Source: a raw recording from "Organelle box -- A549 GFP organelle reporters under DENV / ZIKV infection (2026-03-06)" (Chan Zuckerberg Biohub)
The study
Live human A549 lung adenocarcinoma cells, each well carrying one GFP-tagged organelle marker, are imaged every 6 h in dengue-infected, Zika-infected and two uninfected wells. For this marker there are 9 dengue, 8 Zika and 17 uninfected fields; fields of one well may overlap and are not independent replicates.

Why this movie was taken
It is one field of the dengue well (C4), part of a collection made to compare organelles across conditions; nobody chose it for what it shows. Left: GFP-tagged ATG101, a marker for autophagosome formation sites, as a maximum projection that may not span the cells' whole depth (gamma 0.7, fixed contrast, brightest parts can saturate, reduced in size). Right: label-free phase, one plane. Spinning-disk confocal, 0.353 µm per pixel. Four frames, at 0, 6, 12 and 18 h after the first; filming began a few hours after virus was added, exact delay and dose not given. No channel reports which cells are infected. Cells can move, divide or detach unseen between frames. Bleaching, drift and focus are uncorrected.

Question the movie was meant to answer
In a dengue-exposed well, do the ATG101 signal, its distribution, or the cells' shape and number change over 18 h, and if so how?

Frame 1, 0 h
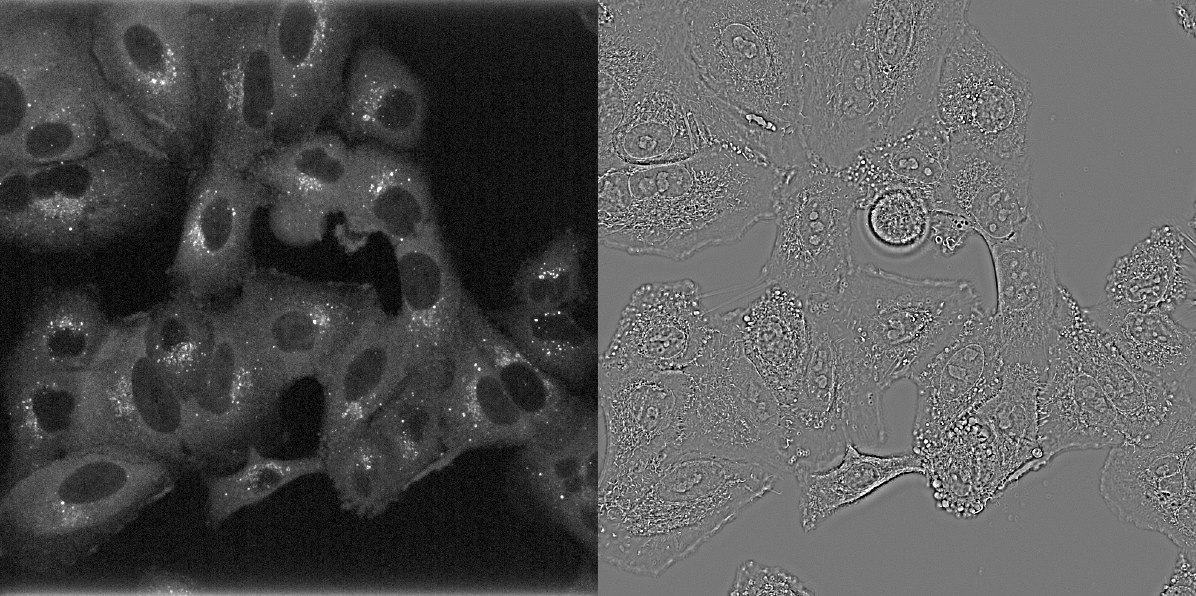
These A549 cells carry GFP-tagged ATG101, which binds ATG13 and stabilises it within the ULK1 complex, with FIP200. In other cells, much of this complex is cytosolic; starvation or stress gathers it at ER-associated sites, where it helps start autophagosomes, and it then leaves. Dengue replicates on remodelled ER membranes and, in other work, induces and exploits autophagy (PMC3185800) while blocking ER-phagy (PMC7670425). The experiment asks whether exposure shifts ATG101 between these pools or harms the cells.

Hours after virus addition, most cells are flat, spread and joined in a patchy sheet with open gaps. ATG101 fills their cytoplasm diffusely and is lower in the nuclei. Most cells also hold bright puncta clustered beside the nucleus, with scattered ones farther out. Some puncta are probably initiation sites, but without a second marker, lysosomal autofluorescence or tag aggregates remain possible, and a snapshot cannot measure autophagic flux.

One cell bordering the central gap has rounded up; its GFP is nearly even, with no excluded nucleus or clear puncta, which suits mitosis but does not rule out early detachment. A few cells at free edges are beaded with refractile knobs; where these stand out from the margin the GFP outline is scalloped too, so they are probably cytoplasm-filled surface blebs, though some inner granules could be lipid droplets or vacuoles. Several cells already hold two or more nuclear profiles. None of this identifies infection, so this frame is a reference rather than an uninfected baseline.

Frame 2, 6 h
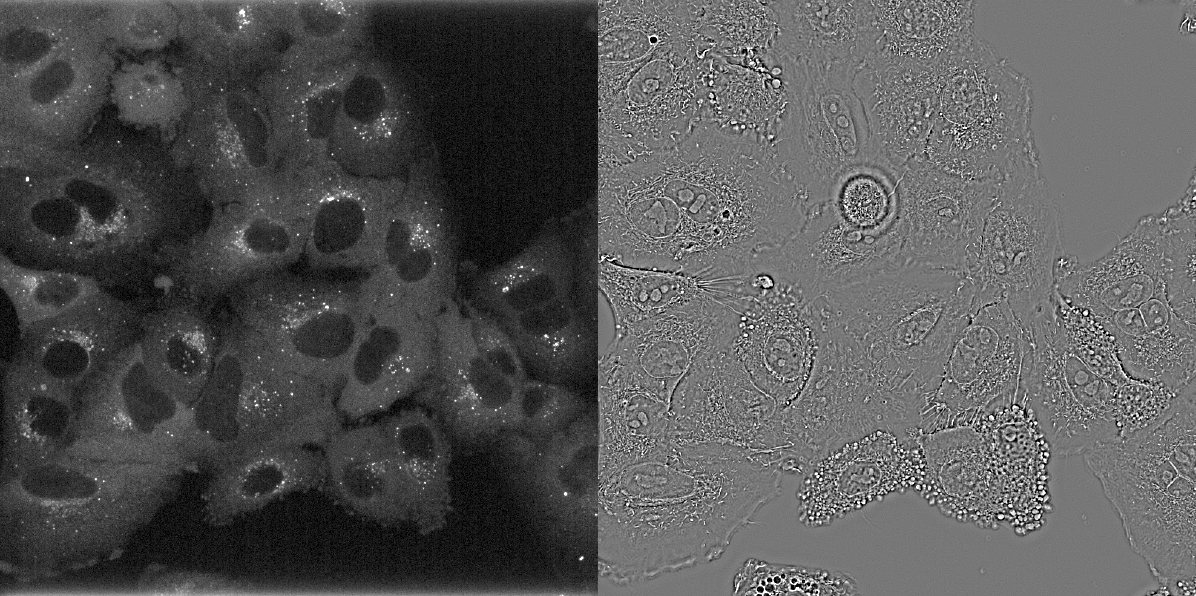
The sheet is closing its gaps: neighbouring cells have spread into the central and left-hand openings, and cells now cover about 82% of the field against 72% at the start. Spreading and migration could do most of this without division, and it argues against widespread collapse.

One cell near the upper left has probably just divided. The flat cell there, with its oval nucleus and juxtanuclear cluster, is gone; two contracted, blebbing cells lie side by side in its place. Neither shows a normal excluded nucleus, and the lower keeps only a small dark spot, as expected if chromosomes are still condensed and nuclei barely re-formed. Their puncta are few and small, which fits the suppression of autophagosome initiation during mitosis in other cells (PMC7138195). The split itself was not filmed, so two injured neighbours remain a weaker alternative.

Elsewhere ATG101 keeps its two pools, with no general move into puncta; in other cells an ATG13 punctum lasts about 3 minutes (PMC7138195), so sites could turn over many times between frames.

A rounded cell still sits near the earlier one, now smaller, over the closed sheet and with no distinct GFP body. If it is the same cell, six hours of rounding weakens the mitosis reading and favours arrest, detachment or death, though it may lie above the projected depth. Cells at the lower edge are now beaded all round with refractile knobs over a scalloped GFP margin, probably surface blebs; infection cannot be assigned from this.

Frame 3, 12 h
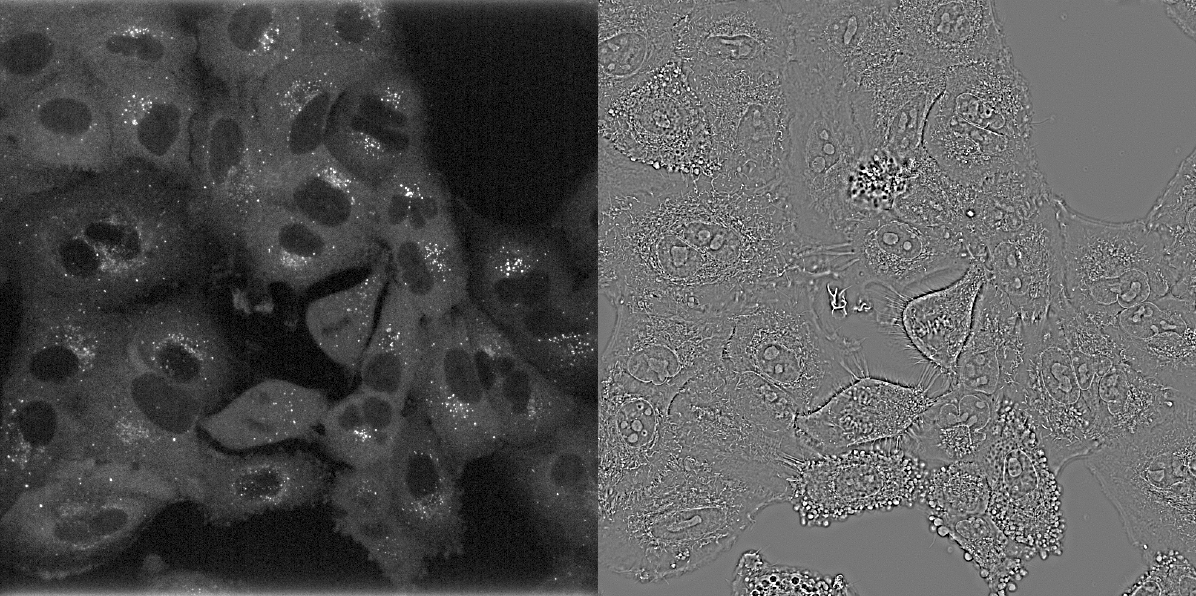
Cells in this sheet are dividing. The broad cell at its centre has probably just done so: its large nucleus and spread body are gone, and two compact cells of similar size face each other across bare ground, trailing retraction fibres. Instead of full nuclei each holds only small, thin zones that exclude ATG101, as expected of daughters whose nuclei are still re-forming, and their puncta are scattered rather than clustered beside a nucleus. Thickness could mask some puncta; division itself fell between frames, but two merely retracting neighbours should have kept full-sized nuclei.

The pair of contracted cells near the upper left has flattened into two neighbours, each with a clear nucleus and a bright juxtanuclear cluster, so those daughters have completed division and regathered their puncta. At the upper right free edge, a cell that had one round nucleus now holds two elongated nuclei lying side by side, with a cluster of puncta on each outer flank. This is probably a third division, although whether cytokinesis finished is unclear.

The rounded cell is replaced by a dark, clumped mass without distinct GFP, which favours death of that cell rather than mitosis. Bleb-rich margins have smoothed on some cells at the left and right, persist along the lower edge and have appeared on another upper-left cell, suggesting reversible surface activity. Elsewhere ATG101 keeps its juxtanuclear clusters, with puncta per cell area essentially unchanged since the start. One death cannot be attributed to dengue.

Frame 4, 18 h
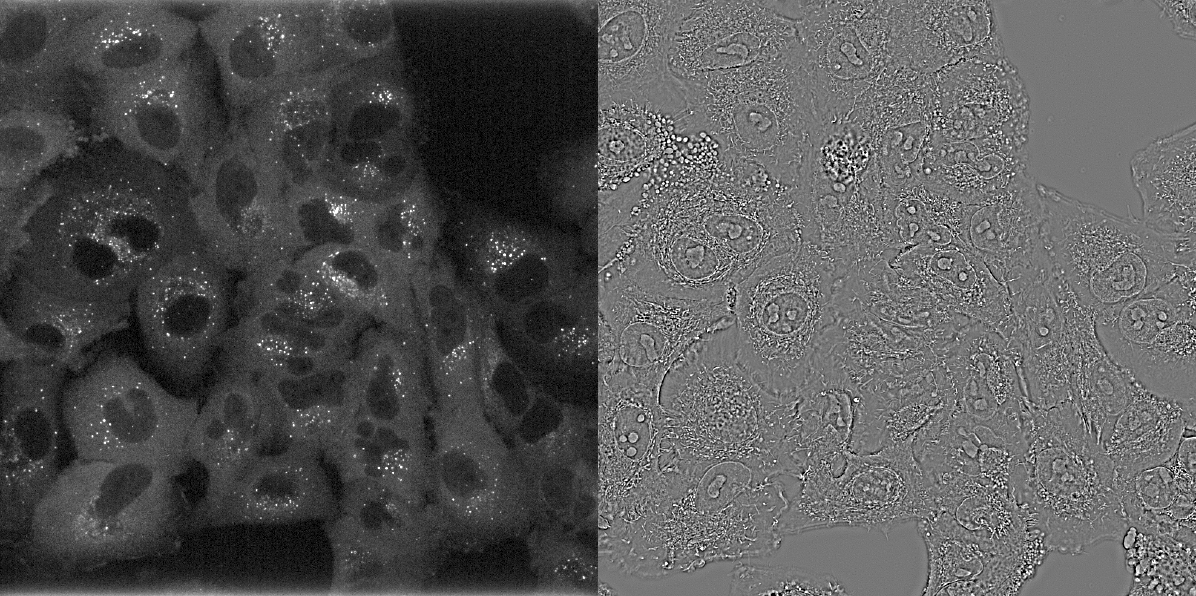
The sheet has closed over its central gap, and the two compact cells have apparently respread into it. Flat cells there now exclude ATG101 from clear nuclei and carry juxtanuclear puncta, which fits daughters leaving mitosis, rebuilding nuclear envelopes and regathering perinuclear organelles. Several nuclei are lobed or fragmented, with small satellites. If these are the daughters, the division may have missegregated chromosomes, but the parent's nucleus was no larger than some neighbours' nuclei. The fragmented nucleus at the lower right of the group probably belongs to a cell already lobed at 12 h. Lobed and multiple nuclei also occur in uninfected wells, so the virus need not be involved.

Blebs along the lower edge have largely smoothed, supporting reversible surface activity, though a cell at the upper left and others at the lower right are now beaded. The dead mass is more compact, and no spreading loss surrounds it.

ATG101 keeps both pools, but bright puncta have become denser: about 20% more per cell area than at 12 h, with roughly twice as many around the nuclei of the left binucleate cell. Slightly sharper focus explains only part of this. Two other fields of the dengue well rise by a similar amount, while three uninfected fields do not. More frequent or longer-lived initiation sites could cause it, as could crowding, a difference of this one well, or lysosomal signal. The increase is a hint worth testing, not evidence that dengue causes it.

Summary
ATG101 belongs to the ULK1 complex, which in other cells is recruited from the cytosol to ER-associated sites to start autophagosomes. Throughout this movie, A549 cells keep a diffuse cytosolic ATG101 pool, largely excluded from nuclei, plus puncta clustered beside the nucleus. Punctum density is steady from 0 to 12 h, then rises by about 20% per cell area at 18 h, without the cytosolic pool visibly emptying.

The sheet itself is more changeable. Cells cover about 72% of the field at 0 h and 87% at 18 h. An upper-left cell is replaced at 6 h by two contracted, blebbing cells without normal nuclei; by 12 h both are flat and have nuclei, so it almost certainly divided. By 12 h the closed central gap has reopened around two compact cells with barely re-formed nuclei, probably daughters of a broad cell, and a cell at the upper right has gone from one nucleus to two. By 18 h flat cells have closed the gap again, several with lobed or multiple nuclear profiles. A cell that was round at 0 and 6 h is probably the dark, clumped remnant seen at 12 and 18 h. Blebbed margins come and go.

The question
Partly answered. Within this field, the two-pool arrangement persists, but bright puncta become denser between 12 and 18 h (about 20% per cell area, roughly double in the left binucleate cell); slightly sharper focus accounts for only part of it. Two other fields of the same dengue well rise by about 20% over the same interval, whereas three fields from two uninfected wells are flat or slightly lower. All three dengue fields come from one well, so a well effect is as possible as a viral one. Cell shape changes locally through division, blebbing and respreading. Two to three cells probably divided and one probably died; net number is uncertain because cells cross the field edges. Blebbing, lobed nuclei and growing cover also occur in the uninfected fields. The movie cannot assign any change to dengue. That needs an infection marker and independent replicate wells.

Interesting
1. Juxtanuclear puncta are present in every frame, although an ATG13 initiation site lasts only about 3 minutes in other cells (PMC7138195), and they become denser at 18 h in the three dengue-well fields measured. They could be renewed sites, stalled complexes, lysosomal autofluorescence or tag aggregates. Image untagged cells, FIP200 and LAMP1 co-markers, and minute-scale movies with ULK1 or VPS34 inhibition, in replicate wells stained for dengue antigen.

2. Cells caught around division have scattered puncta without a normal juxtanuclear cluster, and the upper-left daughters regain bright clusters within six hours. This fits mitotic suppression of initiation (PMC7138195), though rounding could also disperse or hide puncta. My confidence is moderate. Lobed nuclei in the former gap at 18 h could reflect missegregation, but lobing also occurs without virus; confidence there is low. Film histone-labelled cells every few minutes, with and without virus.

3. Bead-like blebs on lower-edge cells are prominent at 6 and 12 h and largely smooth by 18 h, while another cell gains them. The GFP outline is scalloped with them, so they are probably cytoplasm-filled. Reversible cortical contractility at a free edge is plausible, and uninfected cells do it too. My confidence is moderate. Use fast imaging with membrane and actin markers, then inhibit ROCK, and score blebbing against dengue antigen.

